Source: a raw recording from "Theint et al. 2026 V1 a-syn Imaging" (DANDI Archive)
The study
Thy1-jRGECO1a mice were injected in primary visual cortex (V1) with alpha-synuclein pre-formed fibrils, which seed aggregates, or a control solution, then imaged awake through a cranial window over the following months. The authors study how cortical alpha-synuclein pathology, as in Lewy body dementias, affects spontaneous and visually evoked neuronal activity.

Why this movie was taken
It is one of many recordings, not chosen for what it shows. The awake, head-fixed mouse faces a black screen 6 months after injection; the file does not say which injection it got. Two-photon imaging of upper-layer V1. Left: jRGECO1a fluorescence, a calcium indicator that brightens when neurons and their processes fire; it does not report aggregates. Right: same field, dF/F against each pixel's 30th percentile in this clip, 0% (black) to +61% (white), smoothed; faint flickering grain is photon noise. Pixels are 1.1 µm. The clip is a 59.6 s excerpt, 150 frames about 0.4 s apart, each averaging four raw frames, which blurs brief events. Frames were rigidly aligned; motion in depth remains and bleaching was not corrected. Contrast is fixed within this movie; orientation may be rotated or mirrored.

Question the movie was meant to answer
What spontaneous activity, if any, occurs in this field without a visual stimulus, and where and when?

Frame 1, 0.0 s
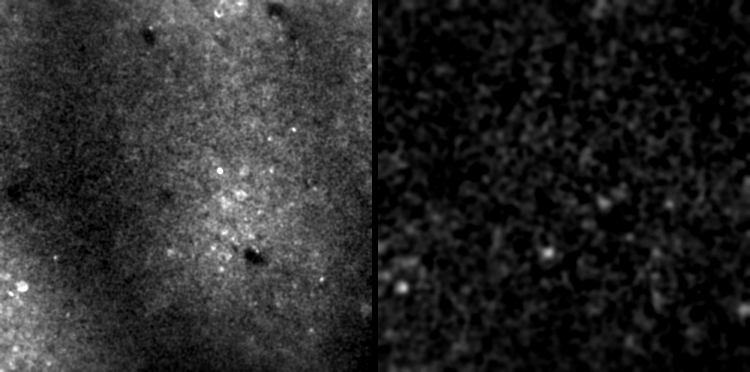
This is the upper cortex of an awake mouse's V1, where pyramidal neurons exchange excitation through a dense felt of dendrites and axons, restrained by local inhibitory cells. In Thy1 lines the indicator is carried mainly by excitatory neurons. Spikes open voltage-gated calcium channels, and calcium binding brightens jRGECO1a within tens of milliseconds, with decay over hundreds, so brief firing is partly averaged away here. Without patterned visual input, activity should come from recurrent circuits, thalamic drive and arousal or movement. Alpha-synuclein is a presynaptic protein, and seeded aggregates could alter this balance, but nothing here identifies this animal's injection.

The tissue is largely quiet now. Diffuse neuropil fluorescence dominates, with a few bright rounded or ring-like profiles, probably somata with indicator-poor nuclei, clustered mid-field and near two edges. Sharp puncta may be processes in cross-section or indicator trapped in lysosomes, known for jRGECO1a. Compact dark gaps are probably vessels, and the broad dim bands may be shadows of overlying vessels.

In dF/F, a handful of isolated spots exceed the grain; the one near the lower-left edge coincides with a bright cell-like profile, and weaker ones lie around the central cluster. These suggest sparse local calcium elevation, but one frame cannot separate firing from noise or small depth shifts. No population-wide event is under way.

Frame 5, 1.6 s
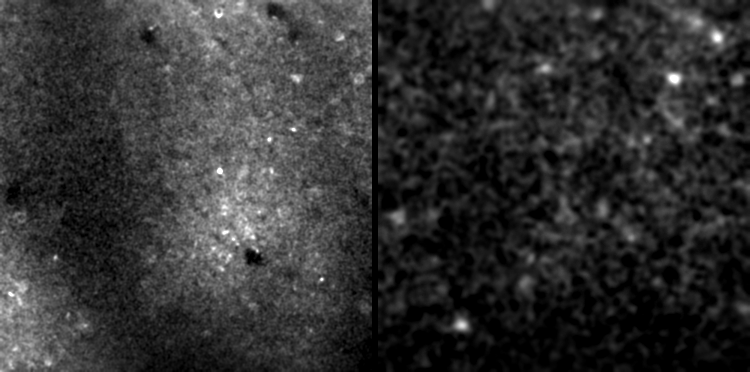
Single neurons are firing in turn, and by the end several are active together over a raised neuropil signal. The lower-left cell stays bright for one more frame (0.4 s) and is back at baseline by 0.8 s while nearby puncta hold steady, so its earlier signal was probably a true calcium transient. A different cell at the lower-left edge peaks at 0.8 s and has nearly faded by 1.2 s, when the ring-shaped soma at the upper edge brightens. At 1.6 s two upper-right somata brighten strongly, with another cell in the lower left and weaker ones elsewhere.

Such rapid onsets and sub-second decays fit short spike bursts. The diffuse rise, strongest in the upper field, probably reflects many weakly active dendrites and axons, perhaps under shared cortical or arousal-related drive. Vessels stay in place, but some puncta sharpen, so a small depth shift could contribute. One frame of coactivity does not establish synchrony.

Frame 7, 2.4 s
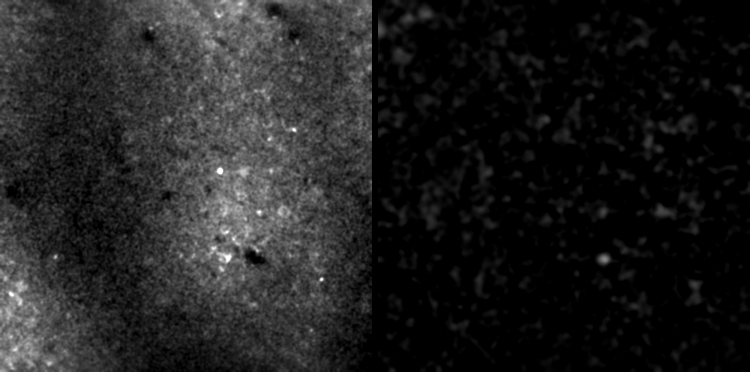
The network falls back from its brief coactive moment to near-baseline, with firing passing among only a few cells. By 2.0 s the two upper-right somata and the lower-left cell have lost their signal, so their bursts probably ended within a frame, which jRGECO1a's decay allows. A ring-like cell at the left edge stays elevated and a new small source lights up right of centre; by 2.4 s both have faded. Only a ring-shaped soma in the central cluster, beside the vessel, then stands out modestly.

The neuropil signal drops in two steps, mildly by 2.0 s and almost everywhere by 2.4 s, from about 6% above baseline to about 3% below, as expected if shared synaptic drive wanes. The central vessel gap keeps its size and the fixed bright puncta keep their brightness through the fall, so a real drop in calcium is likelier than a loss of focus. Fewer cell profiles show at 2.4 s, which quieter cells would also give, although a small depth shift remains possible.

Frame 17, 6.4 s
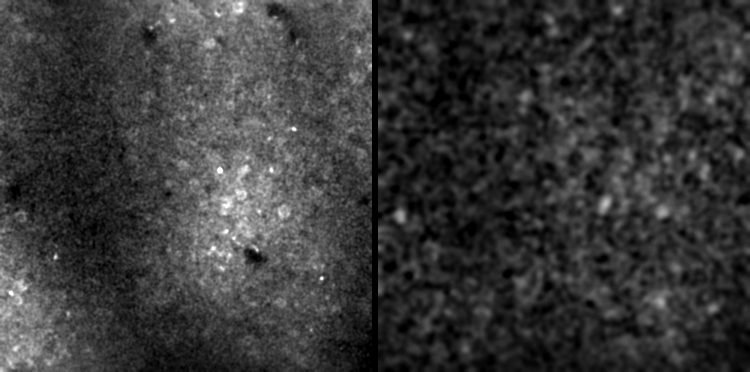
Neurons scattered across the field fire in brief, mostly separate bouts, while the neuropil signal rises twice, moderately at 3.6–4.0 s and more strongly at 6.4 s. A lower-left soma brightens strongly at 3.6 s, stays up for one more frame and has largely faded by 4.4 s, when upper-right cells are active. A lower-right soma dominates at 5.2 s, then dims by 5.6 s as a neighbour appears. This order shows no steady travelling path.

An upper-middle soma active at 3.6 s is active again at 5.6 s, and an upper-right site recurs at 4.4 and 5.6 s. Repeated transients at the same sites favour real firing, perhaps from cells repeatedly pushed past threshold by fluctuating recurrent input.

At 6.4 s the diffuse rise, about 9% above baseline, is strongest in the centre and right, with modest peaks in central somata and a left-edge cell. Shared drive is the likeliest cause, because the vessel gap and the fixed puncta barely change, although some central rings sharpen and a small depth shift could add to it. This is not clear evidence of a synchronous event.

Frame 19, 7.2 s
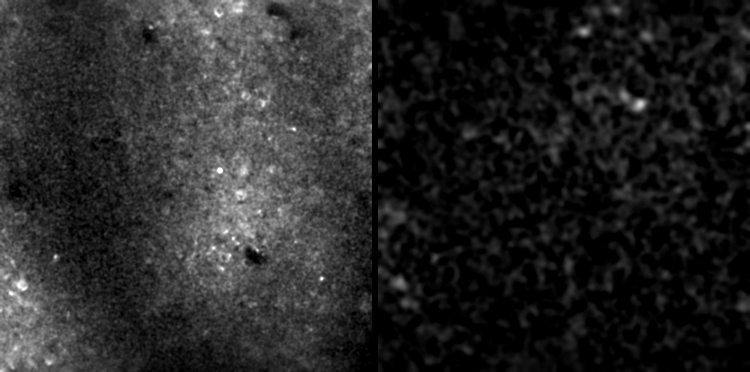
The shared neuropil signal subsides while firing passes to a few neurons elsewhere. The diffuse elevation weakens at 6.8 s and is near baseline across the field by 7.2 s, as expected if common synaptic drive wanes. The central somata lose their peaks within one frame, whereas the left-edge cell stays elevated through 6.8 s before fading, perhaps because it fired for longer.

At 7.2 s two neighbouring ring-shaped somata in the upper-middle field brighten, one much more strongly, with weaker sources near the upper edge and in a lower-left soma. These local rises against a falling background suggest cell-specific firing, and the adjacent pair may share input, though one frame cannot show that.

The central vessel gap changes little, but several central rings and puncta fade or sharpen, so a small depth shift may add to the dimming and even help reveal the pair. The activity remains sparse and shifting, with no travelling wave.

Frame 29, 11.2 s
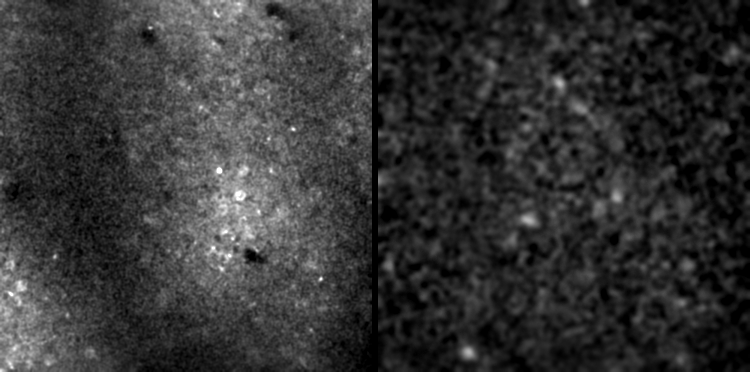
Firing narrows to a few strong, separate neurons as the shared neuropil signal ebbs, then the diffuse signal returns. The neuropil is elevated at 8.0 and 8.4 s with only modest cellular peaks, but by 9.2 s a ring-shaped soma right of centre dominates. It is still bright at 10.0 s, suggesting sustained or repeated spiking, when two upper-field somata also brighten strongly against a low background. A global depth shift would not easily produce such selective rises.

One of these is the weaker member of the 7.2 s pair, now active without its neighbour, which weakens the idea that shared input drives both.

By 10.4 s only faint residual signals remain and the whole field reaches its lowest level yet, about 7% below baseline, perhaps a lull in recurrent excitation. At 11.2 s the neuropil rebounds to about 7% above baseline, with modest peaks in a central ring-shaped soma and scattered other sites. The fixed bright puncta hold their brightness in the lull while the neuropil dims, so a real swing in calcium explains it better than lost focus or weaker light.

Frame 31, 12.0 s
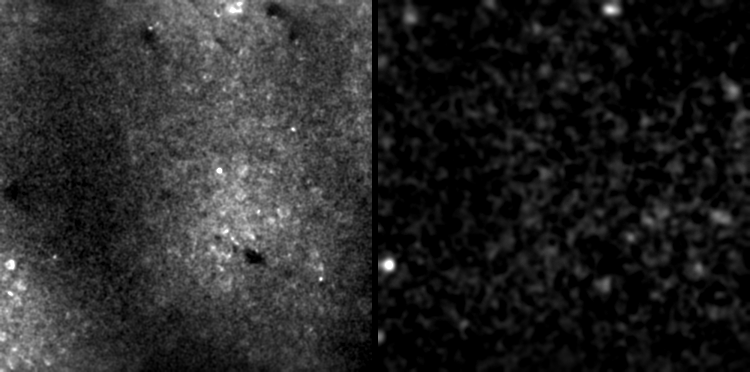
Two separate neurons or small groups fire as the neuropil rebound collapses, so strong cellular activity again coincides with waning diffuse activity. A soma at the left edge brightens abruptly at 11.6 s and remains bright at 12.0 s, which fits a burst or repeated spiking across both frames. The cell just below it brightens weakly at 11.6 s and then fades, so any shared input does not keep both active. At the upper edge, a soma or tight group rises modestly at 11.6 s and more strongly at 12.0 s.

The diffuse signal falls first in the upper right, then across nearly the whole field by 12.0 s, while two small sources right of centre appear and fade. Waning synaptic drive is the simplest explanation. Central ring-shaped somata that had brightened at 11.6 s also fade by 12.0 s, as they would when their own bursts end, and the fixed structures around them change no more than usual. The left-edge and upper-edge rises run against the general fall, which makes real firing there more secure.

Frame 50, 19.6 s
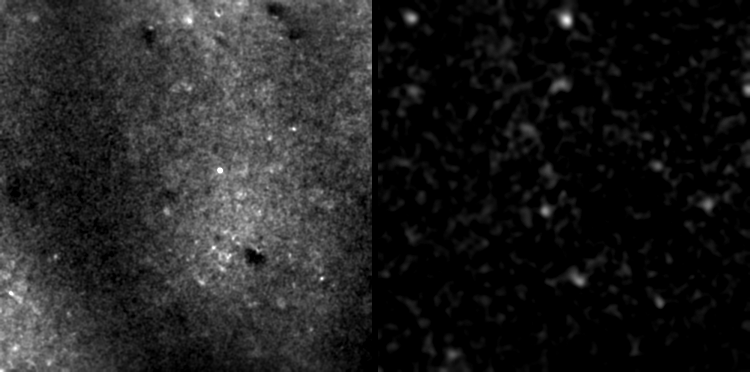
Neurons fire in a shifting relay through broad and regional neuropil rises and one deep lull. The left- and upper-edge bursts are over by 13.2 s, when an upper-middle soma dominates, joined by a right-edge soma that stays bright at 13.6 and 14.0 s. By 14.4 s these have faded, and weaker sources appear in the lower left and upper right. At 14.0 and 14.8 s the neuropil lifts mainly in the lower half.

At 16.0 s the neuropil is raised widely, with a local peak around a bright soma left of the bright central punctum, and by 17.2 s almost all signal is gone, a lull about as deep as that at 10.4 s. The central vessel gap and nearby puncta hold steady between these two frames, so a real ebb in shared synaptic drive is plausible.

Firing then resumes: two separate upper somata brighten strongly at 18.4 s, and a soma beside the central vessel saturates at 18.8 s with another in the lower right, over a neuropil rise. By 19.6 s another upper-edge cell and several weaker sites replace them. An upper-left site weakly active at 12.0 s recurs.

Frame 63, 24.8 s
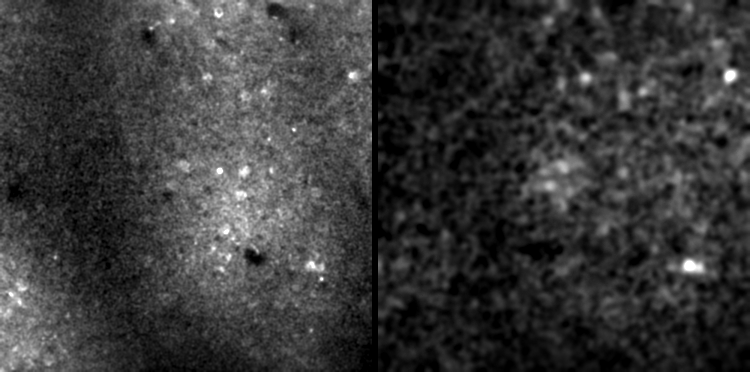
The network passes through another near-silent lull, then rebounds with strong cellular firing and a broad neuropil rise together. Before the lull, individual neurons take turns: a ring-shaped soma right of centre fires at 20.4 s, a lower-right soma strongly at 21.2 s as the neuropil lifts, and the ring-shaped cell again from 21.6 to 22.4 s, peaking at 22.0 s while the neuropil rises mainly in the lower half. By 23.2 s almost all signal is gone, about 8% below baseline, while the central vessel gap and fixed puncta hold, so a real ebb in recurrent drive is plausible.

At 24.0 s separate somata left of centre and in the lower right fire against a still-low background; the lower-right one is the cell that fired alone at 5.2 s. They fade as the diffuse signal climbs by 24.8 s to about 9% above baseline, mainly in the centre and right. The lower-right soma from 21.2 s then fires again, with an upper-right cell. This weakens my 12.0 s suggestion that strong cellular activity goes with falling neuropil. Shared excitation probably contributes, and the unchanged puncta argue against a depth shift. The recurring sites favour genuine repeated bursts.

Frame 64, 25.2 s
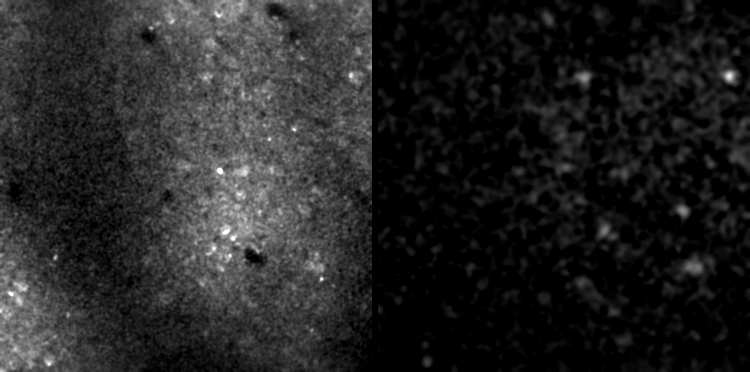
The shared excitation of the rebound collapses within one frame, leaving a few neurons with fading calcium. The neuropil signal drops from about 9% above baseline to baseline almost everywhere, with a faint remnant in the upper right, so the broad rise was brief. The lower-right soma falls from saturation to a weak residue, whereas the upper-right cell dims but remains the brightest source, and the upper-middle soma keeps a modest signal. This unequal decline suggests that the upper-right cell spiked later or longer, while the lower-right burst had probably ended and its calcium was being cleared. A fall this fast fits the indicator, whose half-decay in Thy1-jRGECO1a lines was 110–180 ms in anaesthetised mice (PMC6181368).

Against this fall, a ring-shaped soma in the central cluster and a small source right of centre brighten modestly, perhaps from a few late spikes. Several neighbouring central somata fade, as they would when their own firing stops. A small depth shift could still help reveal the central ring, so its rise is less certain as firing.

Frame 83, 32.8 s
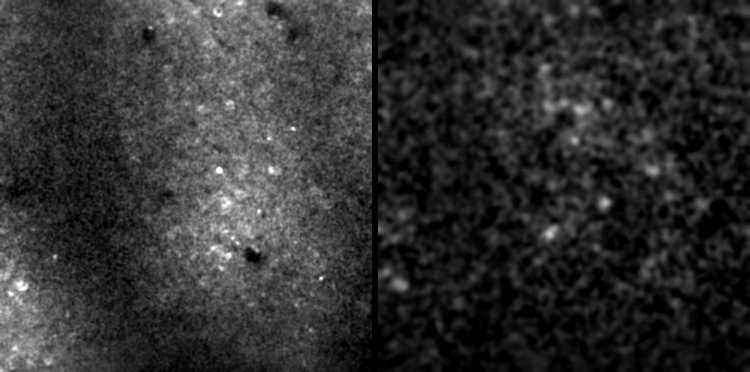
The network dips for about a second, then alternates strong bursts in separate neurons with repeated broad rises, before another lull. At 25.6 s almost all signal is gone, and at 26.0 s the upper-right cell from 25.2 s fires again. At 26.8 s the neuropil rises across the field as a lower-right soma, right beside the one that burst at 24.8 s, saturates together with a lower-left soma; the lower-left one is still saturated at 27.2 s, with a right-edge cell also strong. An upper-edge soma saturates at 28.4 s and stays so at 28.8 s, suggesting sustained or repeated spiking, as left-edge and lower-right cells become active and the neuropil declines. A depth shift would not easily brighten single somata so selectively.

After a lone left-edge burst at 30.0 s, the neuropil is elevated again at 30.4 s. Several ring-shaped upper-middle somata are active, and the upper-right cell fires once more. Almost everything is low from 31.2 to 32.0 s, then the diffuse signal returns by 32.8 s, strongest in the upper-middle field, with peaks in different upper-middle and central somata and a lower-left cell.

The vessel gap stays nearly fixed, so waxing and waning recurrent drive that recruits changing cells is plausible. However, central and upper rings fade or sharpen between these frames, so a small depth shift may contribute.

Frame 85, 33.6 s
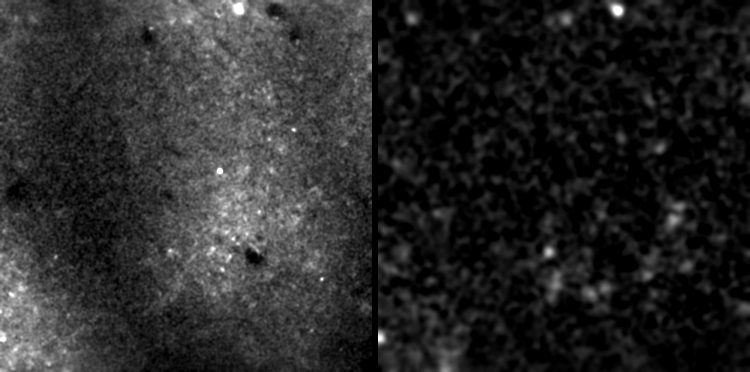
The network again passes from broad, weak coactivity to strong firing in a few separate neurons as shared drive ebbs. The upper-middle and central somata lose their peaks by 33.2 s while the neuropil sinks, and a cell just right of the central vessel brightens sharply, with a weaker source directly below it. Both have largely faded one frame later, which fits a short burst followed by calcium clearance.

By 33.6 s an upper-edge soma saturates and a lower-left edge cell also brightens strongly, against an even lower neuropil signal. These cells are far apart and the upper-edge rise is abrupt, so separate bursts are more likely than spreading excitation.

A small source left of the central cluster stays elevated through both later frames, perhaps from repeated spikes. However, several central rings and a lower-left soma fade as it sharpens, so a depth shift could have revealed it. The vessel gap barely moves, and a shift would not easily explain the upper-edge burst.

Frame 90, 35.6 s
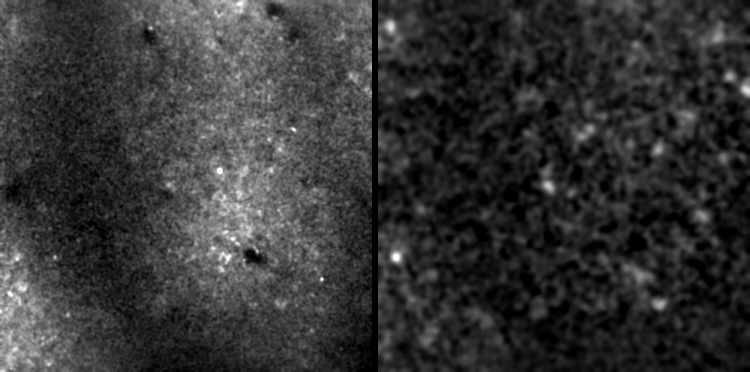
Excitation passes from isolated cells to a short central burst, then, after a brief lull, to a scattered group under a broad neuropil rise. The two edge cells of 33.6 s keep only residues by 34.0 s, while an upper-right cell fires and a ring-shaped neighbour of the upper-edge soma rises modestly, so adjacent cells there spike at different times.

Just below the bright central punctum, an elongated source, probably two touching somata, brightens at 34.0 s, peaks at 34.4 s and leaves a residue at 34.8 s. This rise and decay fits a burst followed by calcium clearance, and coactivity could reflect common local input.

The neuropil sinks at 34.8 s as a lower-right soma fires strongly, the same cell that burst at 24.0 s, then recovers to about 7–8% above baseline. A pair near the right edge strengthens from 35.2 to 35.6 s, joined by a strong left-edge cell and central cells, as expected if returning recurrent drive recruits different neurons. The vessel gap barely moves, although changing central profiles leave some depth motion possible.

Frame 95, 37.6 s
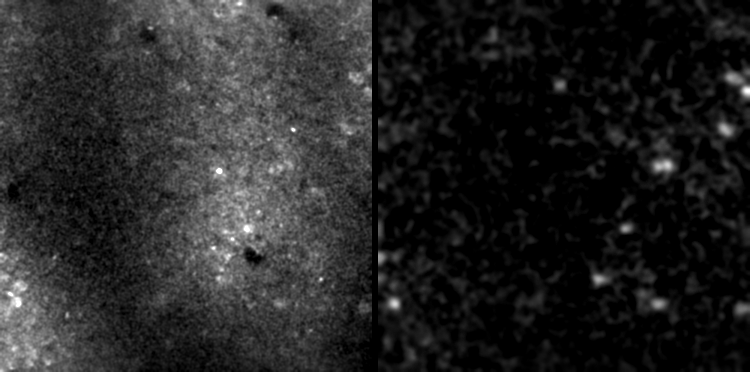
Cortical drive stays high for about two seconds, the longest broad rise so far, while firing passes from edge cells to strong bursts right of centre and beside the central vessel; then the shared neuropil signal ebbs sharply. The neuropil remains roughly 6–9% above baseline through 37.2 s, as expected if common input keeps many dendrites and axons active. The left-edge cell and one member of the right-edge pair peak at 36.0 s and are weaker by 36.4 s. At 36.8 s a compact source right of centre saturates. One frame later it is dimmer while a soma just above the vessel saturates and another below it brightens. With only three sites and 0.4 s sampling, this could be local recruitment or coincidence.

The right-edge pair also fires again at 37.2 s, with the left-edge cell, so these are repeated bouts. By 37.6 s the neuropil is back at baseline and the bursting sites keep only residues, fitting calcium clearance; the source right of centre resolves into two touching profiles, probably neighbouring somata. A separate right-edge soma and a lower-left cell now rise against the low background. The fixed puncta are slightly dim from 36.0 s through 37.6 s, so a small depth shift is likely, but it spans both the high neuropil and its fall and cannot by itself explain the ebb.

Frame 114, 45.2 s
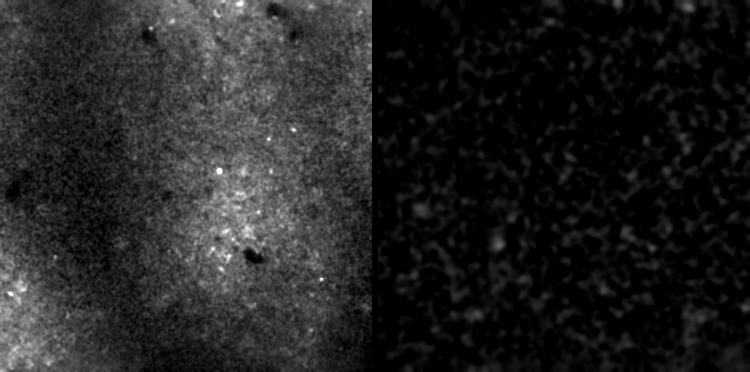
The network goes from strong bursts in a few neurons, through a broad rise in neuropil signal, into its deepest lull so far, and then recovers with another central burst. At 38.8 s two distant somata saturate, one below and to one side of the bright central punctum, next to the pair active at 34.4 s, and one near the lower-left border. The first is still strong at 39.2 s and gone by 40.0 s, and the second leaves only weak signal nearby, as the neuropil rises across the field. An upper-middle soma then brightens and is stronger at 41.6 s, suggesting sustained or repeated spiking while the neuropil ebbs, first in the upper right.

By 42.8 s nearly all signal is gone, and at 43.2 s the field bottoms out about 13% below baseline, with even the dF/F grain abolished. The vessel gap stays in place and the fixed puncta do not dim with the neuropil, as they would under weaker light, greater absorption or lost focus, so a brief drop in calcium across axons and dendrites is the likelier cause. The signal is mostly back by 44.0 s, when two left-edge sites and one just above the vessel are weakly active. At 44.4 s the rebound recruits strong firing in a left-edge soma and several somata around the central vessel, one of which is still active at 44.8 s with an upper-right cell. Only faint sources remain at 45.2 s.

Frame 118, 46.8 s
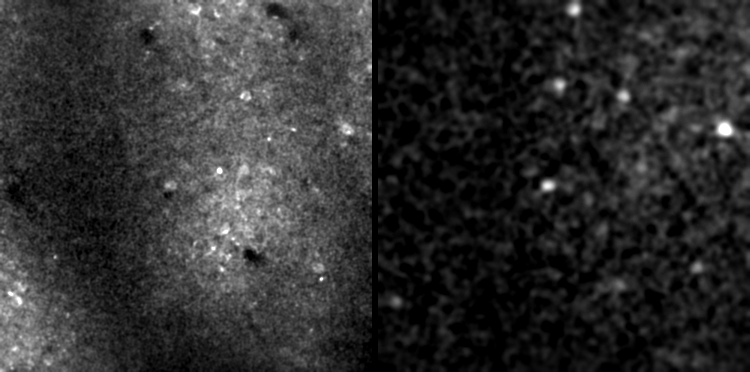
Cortical drive builds weakly for about a second, then recruits several separate neurons together with a broad neuropil rise. At 45.6 and 46.0 s the neuropil signal lifts slightly, with only faint sources, and by 46.4 s it sags again as an upper-middle soma, faint one frame earlier, begins to fire. By 46.8 s that soma is still active, while a right-edge soma, barely elevated before, saturates. A soma left of the bright central punctum brightens strongly, with an upper-edge cell and another upper-middle ring. The diffuse rise is strongest in the right half, where common excitation of many processes is probably greatest.

Like 24.8 s, this pairs strong cellular firing with rising neuropil, suggesting shared input, although 0.4 s sampling cannot establish synchrony. The vessel gap holds, but a central soma visible at 46.0 s disappears and a thin process emerges by 46.8 s, so some depth motion is likely. It would not easily explain the right-edge burst.

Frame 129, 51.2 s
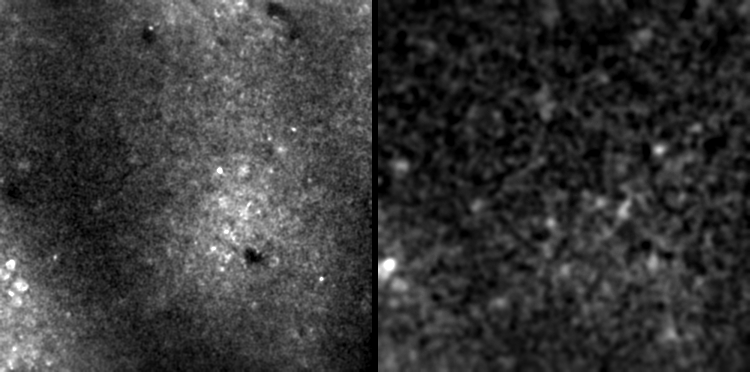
The network passes from the broad coactive moment through a run of central bursts, then into a neuropil rise centred lower in the field. The right-edge soma of 46.8 s is still bright at 47.2 s but quiet by 47.6 s, when two central somata fire against modest neuropil. As diffuse signal returns at 48.4 s, mainly in the centre and upper field, several upper cells rise and a soma below the bright punctum brightens. That soma persists through 48.8 s, when a separate soma near the right edge also saturates, and leaves a dimmer signal beside a newly bright neighbour at 49.6 s, the cell that burst at 38.8 s. This suggests repeated spikes and possibly shared local input.

At 50.4 s the lower-left neuropil is nearly silent while a soma left of the vessel saturates, then loses its signal by 51.2 s. A left-edge soma now saturates instead. The neuropil rise, about 9% above baseline, is clearest in the lower half, as in the weaker rises at 14.0–14.8 and 22.0 s but unlike most of the broad ones, so common drive probably reaches different regions at different times. Central profiles fade and a thin process brightens for one frame; depth motion or a briefly active dendrite could explain this.

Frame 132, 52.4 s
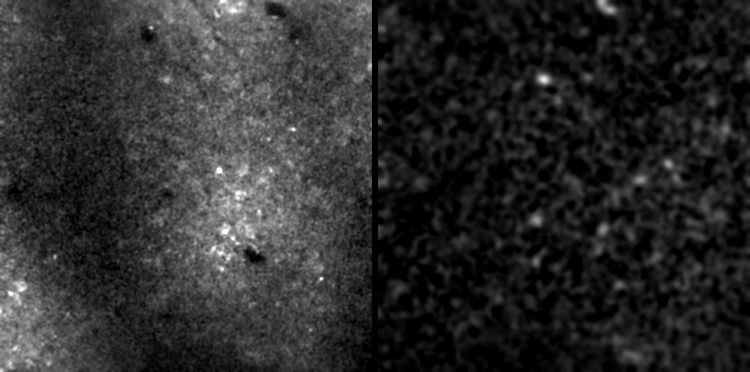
The network slides from the lower-field rise to a weaker but still raised level, while brief bursts pass to other neurons. The left-edge soma falls from saturation to a weak residue by 51.6 s, fitting a finished burst and calcium clearance, while the cell just below it fades more slowly. The soma below the bright central punctum, a site active several times before, then brightens for a single frame. By 52.0 s it is quiet and several separate right-side cells are up, most of them faint or gone one frame later.

An upper-edge soma instead builds from a faint signal at 51.6 s to strong, partly ring-shaped fluorescence at 52.4 s, suggesting repeated spikes adding calcium. An upper-middle soma, at the site active at 3.6 and 5.6 s, also brightens sharply. Meanwhile the neuropil eases from about 9% to about 4% above baseline, lowest in the left half, so shared drive weakens without reaching a lull and these two cells' firing is probably cell-specific.

